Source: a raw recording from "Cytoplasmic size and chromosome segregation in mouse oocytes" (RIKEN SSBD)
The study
The authors artificially decrease or increase the cytoplasm of mouse oocytes, film controls alongside, and ask whether cytoplasmic size affects the acentrosomal spindle and chromosome segregation in meiosis I.

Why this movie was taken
It is one of many recordings made to compare oocytes with different amounts of cytoplasm. The file name suggests Figure 1C, but whether this oocyte is halved, doubled or a control was not recorded. It was not chosen for what it shows and may be uneventful. Left: confocal fluorescence, a maximum projection of 11 planes 4 µm apart; green (EGFP) is probably spindle microtubules and magenta (mCherry) probably chromosomes, both inferred, as the archive names no markers. Right: transmitted light, middle plane only. 0.119 µm per pixel, field 53 µm, so the whole cell may not be visible. 200 frames about 4.87 min apart, 0 to 968.8 min; the stage at the first frame is not recorded. 25 frames are missing and black. Whole-field jumps are probably microscope re-centring. Images are smoothed (gamma 0.8), with contrast fixed for this movie alone, so a weak channel may show mostly background; bleaching is uncorrected.

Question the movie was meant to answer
How do the green and magenta signals change in shape, arrangement and position over time in this oocyte, and does the cell itself change?

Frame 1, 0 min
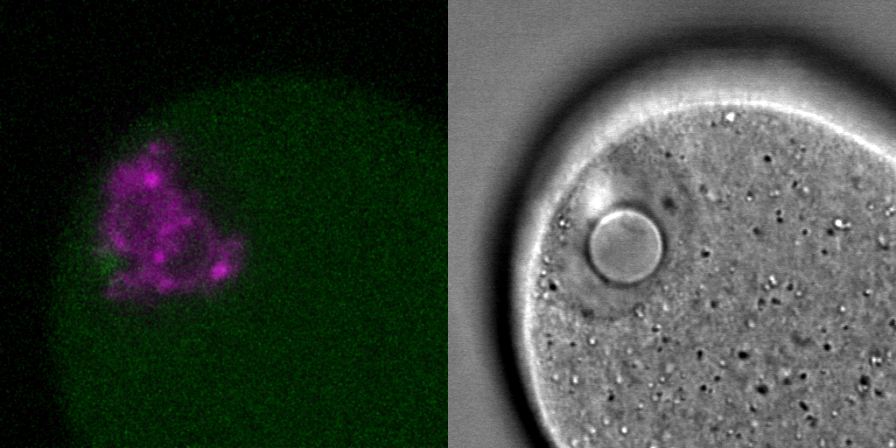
The mouse oocyte is a large cell that stays arrested in prophase of meiosis I until it is released to mature. Normally the nucleus (germinal vesicle) then breaks down, chromatin condenses into 20 bivalents, and, without centrioles, many microtubule-organizing centres (MTOCs) and chromosome-driven nucleation build a bipolar spindle. Actin moves that spindle to the cortex, where homologues separate and a small polar body is cut off. Cytoplasmic volume sets the supply of tubulin and other factors, and dilutes signals made at the nucleus or chromosomes, so changing it tests how spindle assembly and segregation scale.

This oocyte is still at the germinal vesicle stage: a smooth, granule-free nucleus lies close to the cortex and contains a large, sharply bounded nucleolus. The chromatin, taking mCherry as its marker, is diffuse and uncondensed, wrapping around the nucleolus; its brighter foci are probably pericentromeric heterochromatin. A second chromatin-poor hollow may be another nucleolus outside the transmitted-light plane. EGFP, the presumed microtubule reporter, is spread through the cytoplasm with no spindle; one faint patch beside the nucleus could be an MTOC. The chromatin's centre is about 10 µm from the cortex, so the off-centre nucleus may bring the future spindle close to it from the start. The visible cortex curves as if the cell were only about 56 µm across, whereas mouse oocytes are usually 70–80 µm (PMC4728387). That would fit reduced cytoplasm, but most of the cell is out of view, so this is only a hint.

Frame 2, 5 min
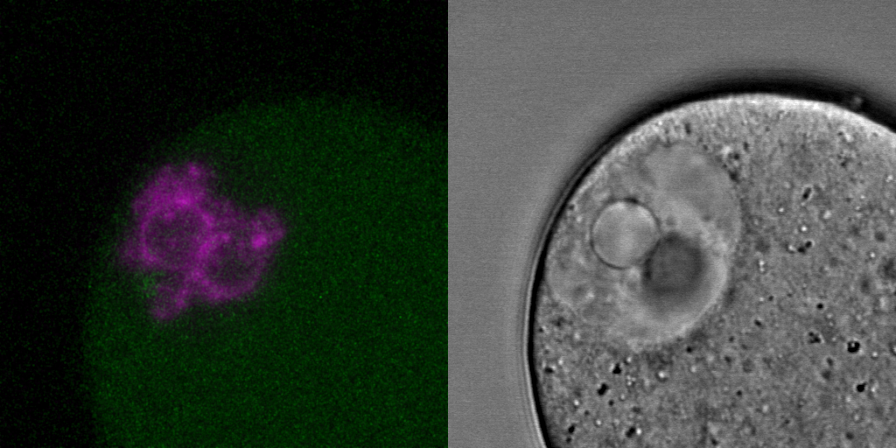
The oocyte remains in prophase arrest or just before germinal vesicle breakdown: its nucleus still excludes cytoplasmic granules, the nucleoli are intact, and no spindle has formed. The suspected second nucleolus is now supported. Two round bodies, one sharp and one dark and blurred, match the two chromatin-poor hollows, with chromatin drawn as a rim around each. The sharp one is probably not the nucleolus seen sharply before, since that one fits the other hollow. The imaging plane has therefore probably moved through the nucleus, so its larger, lobed outline is not evidence of swelling.

The chromatin remains uncondensed, with no separate bivalents. Its slightly different outline could reflect rotation, a new set of planes or modest rearrangement. The faint EGFP patch persists beside the chromatin and moves with it, making a real perinuclear structure, perhaps an MTOC, more likely than noise. Two nucleoli do not reveal whether cytoplasm was added.

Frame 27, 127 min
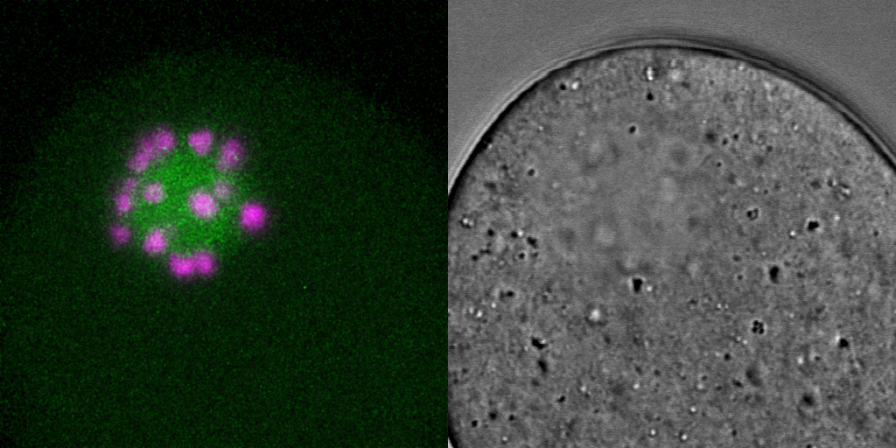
The oocyte has entered meiosis I. Cdk1 activation probably drove germinal vesicle breakdown between 19 and 24 min: at 19 min both nucleoli are still intact, and by 24 min the nucleus is shrunken and lobed, its nucleoli are gone, and the chromatin has condensed into clumps. The cortex around it bulges unevenly, then rounds out by about 50 min, for reasons unclear.

The chromatin then gathers into a compact mass. EGFP is faint beside it at 44 min and forms a clear halo by 68 min, supporting its reading as microtubules. From 88 min this signal fills the interior and the chromosomes separate, until about 14 condensed bodies, probably bivalents, surround a brighter microtubule ball. Some of the expected 20 probably overlap. Growing microtubules and motors pushing chromosomes outward would explain this shell, as known in normal mouse oocytes.

The forming ball also lies deeper than the nucleus did: the chromosomes' centre goes from 8–9 µm beneath the cortex at 24–39 min to about 16 µm by 97 min, then stays there. The rounding of the cortex explains part of this, but the move continues after the outline is smooth, so the array probably drifts toward the cell's interior. There are no poles or metaphase plate yet, so this is prometaphase.

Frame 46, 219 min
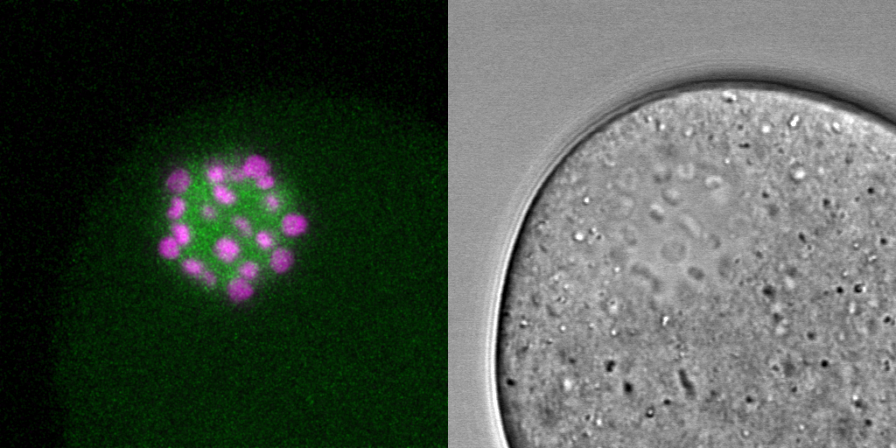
The oocyte remains in prometaphase: its microtubule ball stays about 18 µm across, roughly as at 127 min, with no lasting elongation or pole formation. Bivalents keep changing places, probably because motors and unstable kinetochore contacts move them over the mass. At 190 min they flank a chromosome-poorer core, with microtubules exposed at two opposite ends. This could be an early belt seen side-on, but the outline is round again by 204 min, so it is not firm evidence of bipolarity.

By 219 min about 20 bodies can be separated across the face as well as around the rim, matching the expected 20 bivalents and supporting overlap as the reason for the earlier undercount. A bipolar spindle seen end-on would also look round in this projection.

Bipolarization can take several hours after nuclear breakdown in normal mouse oocytes, so this is not clearly a delay. The spindle region remains granule-free, probably by excluding organelles. The array has begun to drift outward: its chromosomes' centre stays about 16 µm beneath the cortex to 156 min, then goes steadily to 13–14 µm by 219 min. The cell outline keeps its curvature, so slow actin-driven migration is plausible, although a turn of the oocyte could contribute.

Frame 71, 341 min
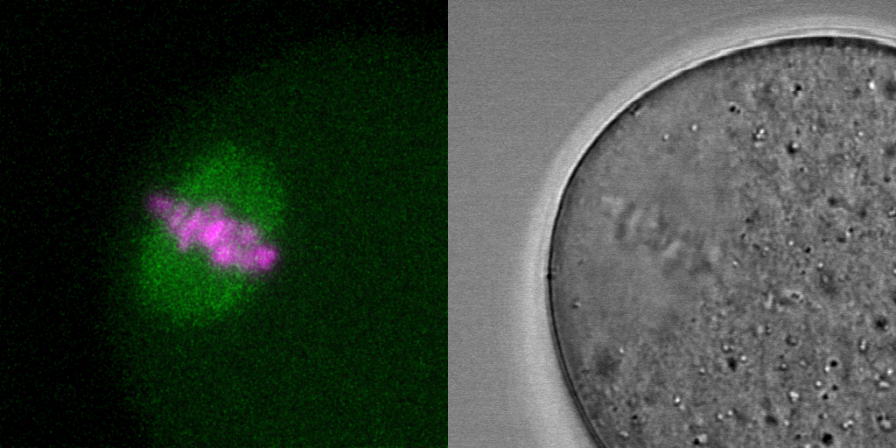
The oocyte now has a bipolar spindle and reaches a metaphase-like state. At 239 min the bivalents still spread across a round microtubule mass. By 258 min microtubules form broad caps on two opposite sides, and by 273–282 min the bivalents are drawn between them into a plate, tighter by 321 min. Motors probably sort microtubules outward, lengthening the array from about 18 to 22–24 µm, while stabilising kinetochore attachments align the bivalents. Blunt poles fit a spindle without centrioles.

The shift may look faster than it was: many bivalents were in one focal plane at 219–239 min, so a disc seen end-on may have tilted side-on.

Length then holds and homologues do not separate, possibly because the spindle checkpoint still restrains anaphase. The chromosomes' centre comes to about 12 µm from the nearest cortex by 239 min and stays at 11–13 µm afterwards. The outward drift therefore precedes the visible bipolar spindle and largely stops once it has formed, so migration to the cortex is incomplete. The spindle lies roughly parallel to that cortex, rather than pole-first; no polar body has formed.

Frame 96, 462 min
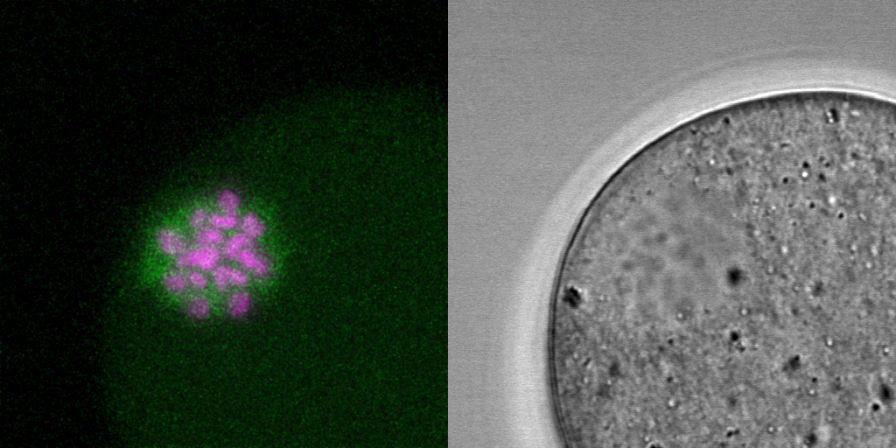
The bipolar spindle appears to turn as a unit until its long axis points along the line of view, while the oocyte stays in metaphase I. At 360 and 380 min microtubule caps still flank a broadening, re-oriented plate. By 399 min about 20 bodies spread across a disc 14–18 µm wide, close to the earlier plate's 17 µm length, with many in one transmitted-light plane. Chromosome scattering would look similar in projection, but fits that shared plane less well. Either the whole oocyte rolled or, with no centrosomal asters to anchor it, the spindle rotated inside.

The count, near 20 rather than 40, argues against homologue separation hidden along the view axis, so cohesion probably still holds the bivalents together. At 462 min microtubules project past one side of the disc, suggesting a slight tilt. The chromosomes remain roughly 10–11 µm from the visible cortex, without clear further migration or a polar body.

This turning strengthens the earlier suspicion that the round array at 219–239 min was already bipolar and seen end-on.

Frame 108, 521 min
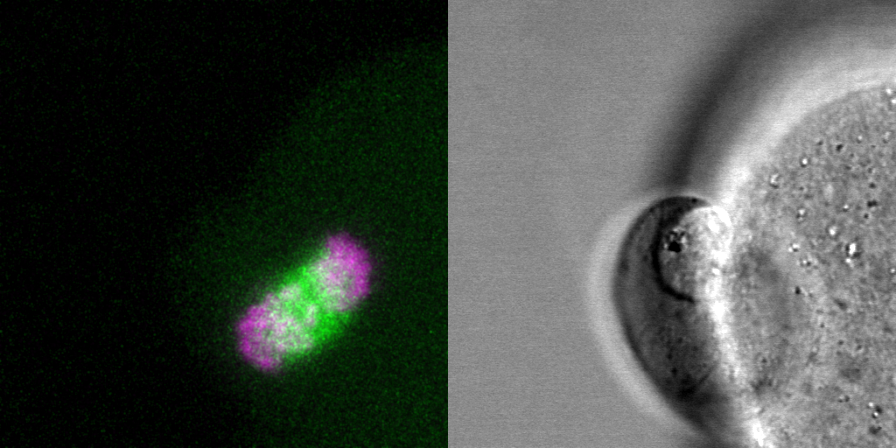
The oocyte has entered anaphase I and is extruding a polar body. About 20 bivalents remain across the end-on disc through 501 min. By 506 min they give way to finer, overlapping bodies in an oval, with microtubules reaching past both its ends, so separation has probably begun. By 511 min the chromosomes form two groups about 11 µm apart, supporting the earlier end-on reading. APC/C probably destroyed securin and cyclin B, releasing separase to cut arm cohesin, within the usual hours-long range after nuclear breakdown.

By 516 min the groups are about 13–14 µm apart. They become compact caps by 521 min but look no farther apart, probably because the spindle is tilted and foreshortened. EGFP brightens between them, probably as falling Cdk1 lets antiparallel microtubules bundle into a midzone. A few bodies lie between the groups at 511 min, and one trails slightly at 516 min. At 521 min mCherry partly fills the gap, more likely from overlap of the tilted sets than from lagging chromosomes.

The cortex bulges at 511 min and more widely at 521 min, probably under actomyosin force. The spindle lies obliquely inside the cortex, then more steeply, apparently reaching into the bulge with one set. The smaller rounded lobe could be a bleb; closure is not yet evident.

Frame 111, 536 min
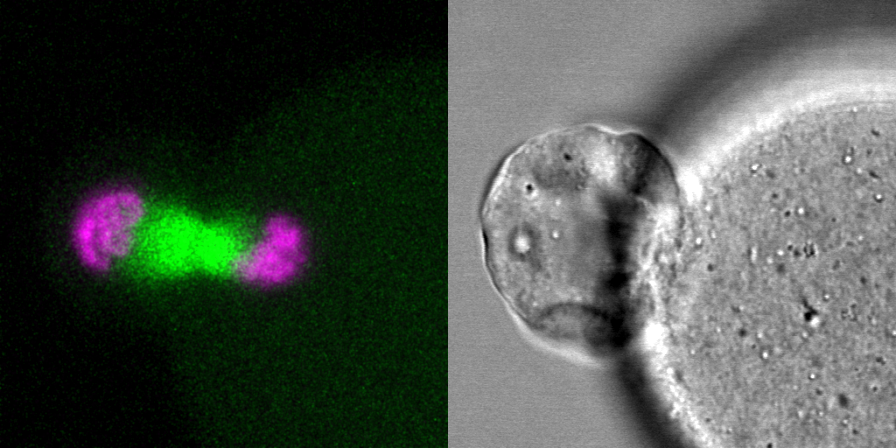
The oocyte passes through late anaphase I and begins to pinch off its polar body. The chromosome sets go from about 12–14 to 18–19 µm apart by 526 min, then to about 20 µm by 536 min. Motors sliding antiparallel midzone microtubules probably drive this, but the first step is exaggerated because the tilted spindle turns into view, so a true fast-then-slow change is not established. Over the same step the spindle swings to point almost straight through the cortex, putting one set in the bulge and the other in the oocyte.

EGFP concentrates between the sets, then narrows to a waist of roughly 5.5 µm by 536 min. The waist lies at the polar-body neck, so an actomyosin ring is probably squeezing the midzone, as in other oocytes; the microtubules still run through it, so abscission is not evident.

The gap between the sets is almost free of mCherry, so no whole chromosome lags there, although a thin chromatin thread could fall below detection. The bulge rounds to about 23–27 µm across. The smaller lobe is no longer sharply separate, but a rounded shoulder remains near where it lay, so it may be out of focus rather than retracted.

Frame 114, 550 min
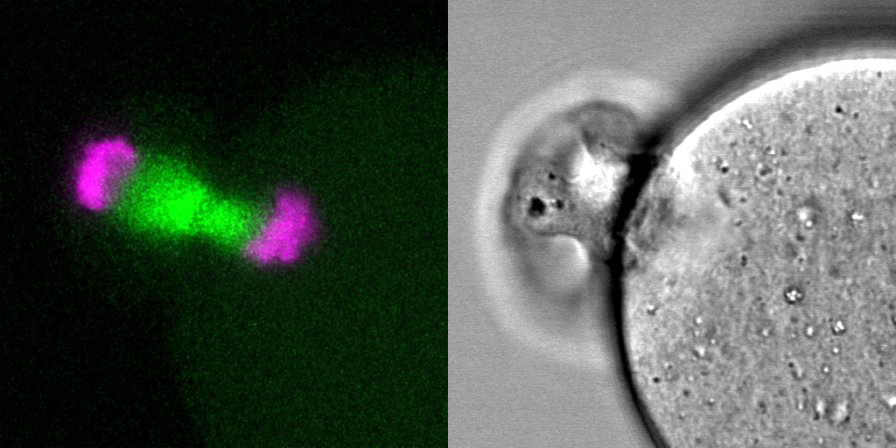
The oocyte is in late anaphase or telophase I, and polar-body separation is advancing but incomplete. The spindle stretches its chromosome sets from about 20 to 23 µm apart by 545 min; by 550 min they are still about 23 µm apart. A pause of five minutes in a spindle that is also turning cannot show that midzone sliding has ended. Each set stays a compact, curved cap, one in the polar body and one in the oocyte. mCherry is close to background between them, so no bridge or lagging chromosome is evident.

The microtubules remain constricted, with a waist of about 4.5 µm, becoming a broad bundle on the polar-body side and a narrower one on the oocyte side. This probably reflects continued squeezing by the contractile ring. A continuous dark boundary also separates the two cells in the transmitted-light plane, but EGFP still spans it, so abscission is not shown.

The polar body becomes indented and lobed, perhaps as actomyosin deforms its cortex. Its blurred outer outline stays wide, so a changed plane or rolling, suggested by the modest spindle tilt, explains the smaller sharp section better than collapse.

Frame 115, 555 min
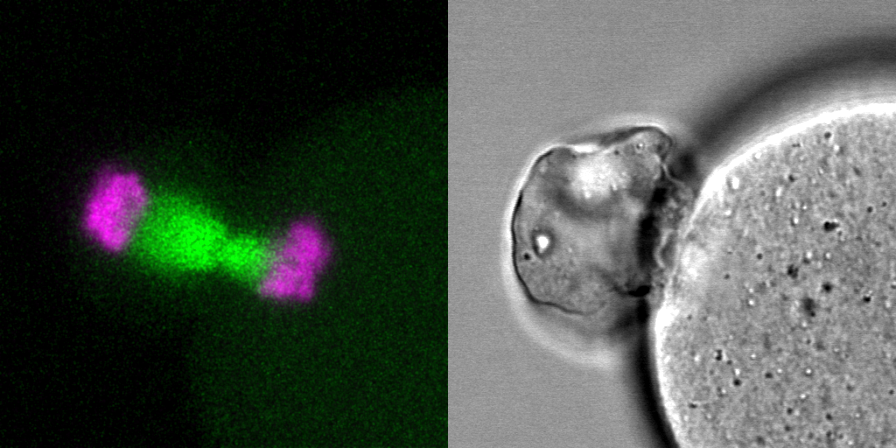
The oocyte is still in telophase I, and its contractile ring is probably squeezing the midzone further. The shoulder between the two microtubule bundles sharpens into a notch about 3.6 µm wide, from about 4.4 µm. The change is small and partly within the blur, but it continues the earlier narrowing. The chromosome sets stay about 23 µm apart, which over a single five-minute step does not show whether spindle elongation has stopped or only paused. EGFP still crosses the notch, so the two cells remain linked by microtubules. These are probably compacting toward a midbody, as in other dividing oocytes, though none is distinct yet.

The polar body now shows a nearly complete, angular outline about 20 µm across, supporting the view that it had not collapsed. Its surface is wrinkled, and folded membrane lies against the oocyte, fitting an actively contracting or slack cortex. The changed granules point to a new focal plane, so the loss of the deep lobes need not mean reshaping. The polar-body chromosome set looks blockier, probably from a slight turn rather than decondensation.

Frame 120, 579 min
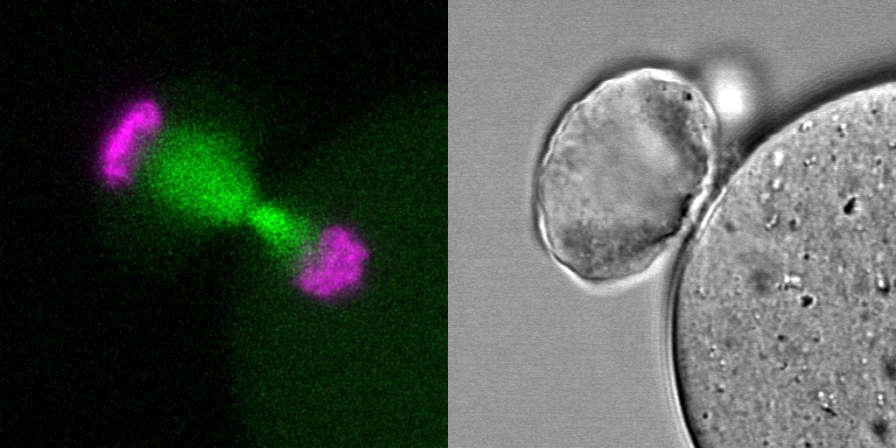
The oocyte is in late telophase I and nearly closed off from its polar body. The chromosome sets move apart steadily, from about 23 to 28–29 µm, so spindle elongation continues. Midzone sliding or the rounding polar body pulling its set outward could explain this, though the spindle turning flatter into view would contribute; the polar-body set becomes a thin, edge-on plate, which fits turning.

The contractile ring probably squeezes the midzone further, as the EGFP neck narrows from about 3.6 to 3 µm. A thin dark line crosses it at 574 min, possibly a dense early midbody, but EGFP appears nearly continuous again at 579 min, so abscission is not shown. On the polar-body side the microtubules fan out and dim, probably as they disassemble, while the oocyte-side bundle stays compact and bright.

The polar body loses its folds and becomes a smooth oval by 574–579 min, fitting relaxing cortical contraction. A separate rounded body, still out of focus, appears beside it from 574 min; it lies where the small lobe was and is probably that lobe persisting as a cytoplasmic fragment. Both chromosome sets stay compact, without a visible bridge.

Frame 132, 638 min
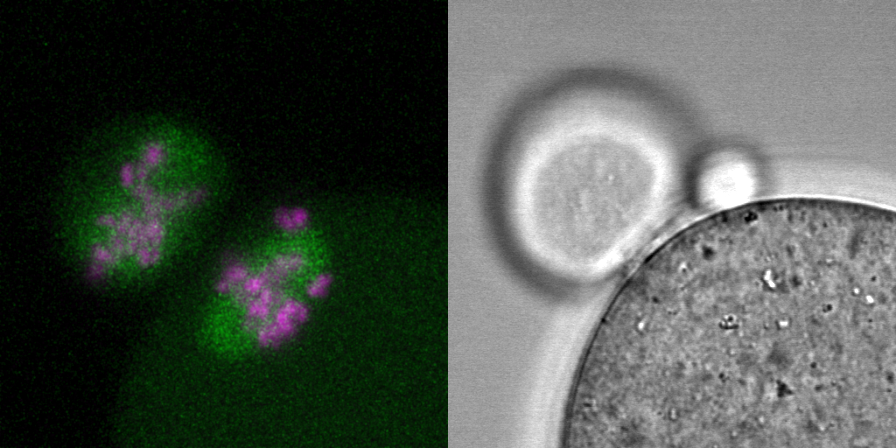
The oocyte leaves meiosis I and begins meiosis II, with no nucleus re-forming between them. The chromosome sets reach about 30 µm apart at 584–589 min, the widest of the division. Midzone microtubules then dim and lose their tight bundling by 599 min; only a faint EGFP strand is left at 604 min, a doubtful trace at 609 min and no distinct link by 618 min. This fits midzone disassembly and probably near-complete separation, though a thin membrane bridge could persist unseen. As the midzone fades, the sets come together from about 28 µm at 599 min to 18 µm by 618 min, probably because it no longer holds them apart, though rolling may foreshorten this.

The oocyte's chromosomes then loosen into separate condensed bodies, probably dyads, around a new microtubule mass just beneath the cortex. Cyclin B resynthesis probably restores Cdk1 activity. By 638 min microtubules show at two ends, but several dyads lie at the edges, so this is prometaphase II. Polar-body chromosomes also scatter, amid more diffuse EGFP.

The polar body rounds up. Beside it, a granular sphere about 8 µm across, sharp at 589 min, suggests the earlier lobe has persisted as a cytoplasmic fragment rather than retracted.

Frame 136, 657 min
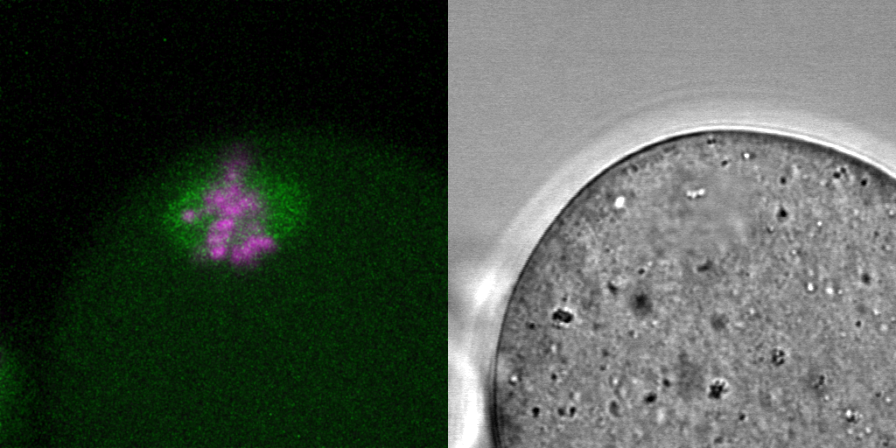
The oocyte is building a bipolar meiosis II spindle and congressing its chromosomes. Between 638 and 647 min most dyads gather into a ragged band, with EGFP-labelled microtubules capping both sides. Motors and stabilising contacts of sister kinetochores with opposite poles probably drive this. One body stays apart toward the cortex through 652 min; by 657 min it appears as a fainter streak meeting the band, while a small body lies near one pole. Alignment is therefore incomplete: late prometaphase II rather than clear metaphase. The spindle, about 17 µm long, lies roughly parallel to the nearby cortex, as is usual in mouse eggs, within granule-poor cytoplasm.

The polar body and cytoplasmic fragment move together away from the spindle: chromosome sets go from about 18 to 28 µm apart by 647 min and beyond 34 µm by 657 min. The polar body may slide as the oocyte turns beneath it, or the spindle may travel along the cortex; rolling adds to the projected change. This favours loss of a stiff midzone tether, without proving abscission. Polar-body chromosomes remain condensed and scattered while visible.

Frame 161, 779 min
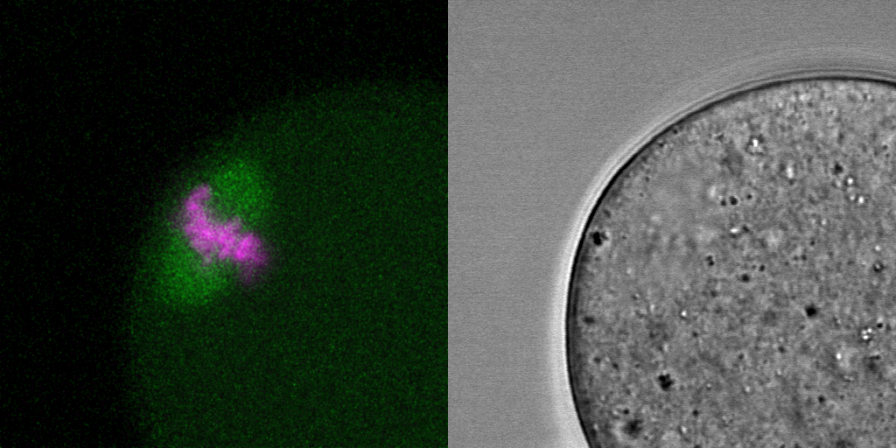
The oocyte completes most of its meiosis II alignment and reaches a metaphase II-like state. At 721 min close to 20 bodies spread over a disc 12–13 µm wide. This fits a plate of dyads seen end-on, though dispersed dyads cannot be excluded. By 735 min microtubules cap both sides of a ragged plate about 5 µm thick, and the plate remains 4–5 µm thick in the clearest side views up to 779 min, when it is hooked at its cortical end. In between it looks broader when the spindle tilts. Sister kinetochores have therefore probably gained stable attachments to opposite poles by 735 min, without measurable tightening afterwards. The outlying bodies seen at 657 min are no longer distinct.

The changing views probably reflect the oocyte rolling: the spindle swings with the nearby cortex yet stays roughly parallel to it, its chromosomes centred 8–9 µm beneath, probably retained by Arp2/3-driven actin flow, as in other mouse eggs.

The dyads do not separate. Emi2 normally blocks APC/C until fertilisation, but arrest is not yet proven. The polar body is no longer in view, so its fate is unknown.

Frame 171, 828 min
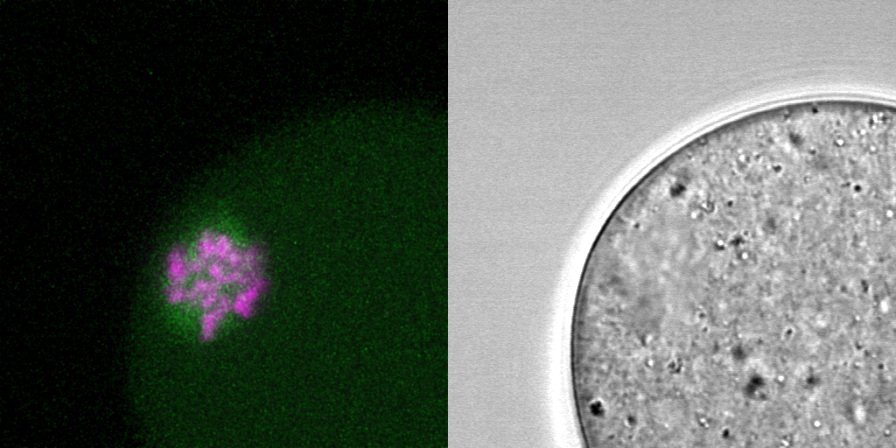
The oocyte stays in a metaphase II-like state, with no sign of anaphase about five hours after homologue separation. Microtubules cap both sides of the chromosomes in a spindle about 16–18 µm long, close to its earlier length. By 828 min close to 20 bodies fill a disc roughly 12–13 µm wide, matching 20 dyads seen end-on. Side-on plates at 794 and 818 min and the granules' changing pattern favour repeated rolling or tilting over scattering and realignment. This lasting intactness strengthens the case for Emi2-mediated arrest, without proving it.

Alignment is looser than the thin 779 min plate suggested: at 813–818 min one rod projects about 3 µm toward a pole, and one also protrudes from the disc at 828 min. It could be a dyad with an unstable or one-sided attachment, or only a long chromosome arm pointing poleward. In mouse eggs more than 20% of kinetochore attachments are still merotelic or lateral at metaphase II (PMC6680117), so such looseness need not be abnormal.

The spindle's chromosomes remain 8–9 µm beneath the cortex in most views. A small mCherry body outside the oocyte at 794 min is probably polar-body chromatin, suggesting the polar body persists beyond view.

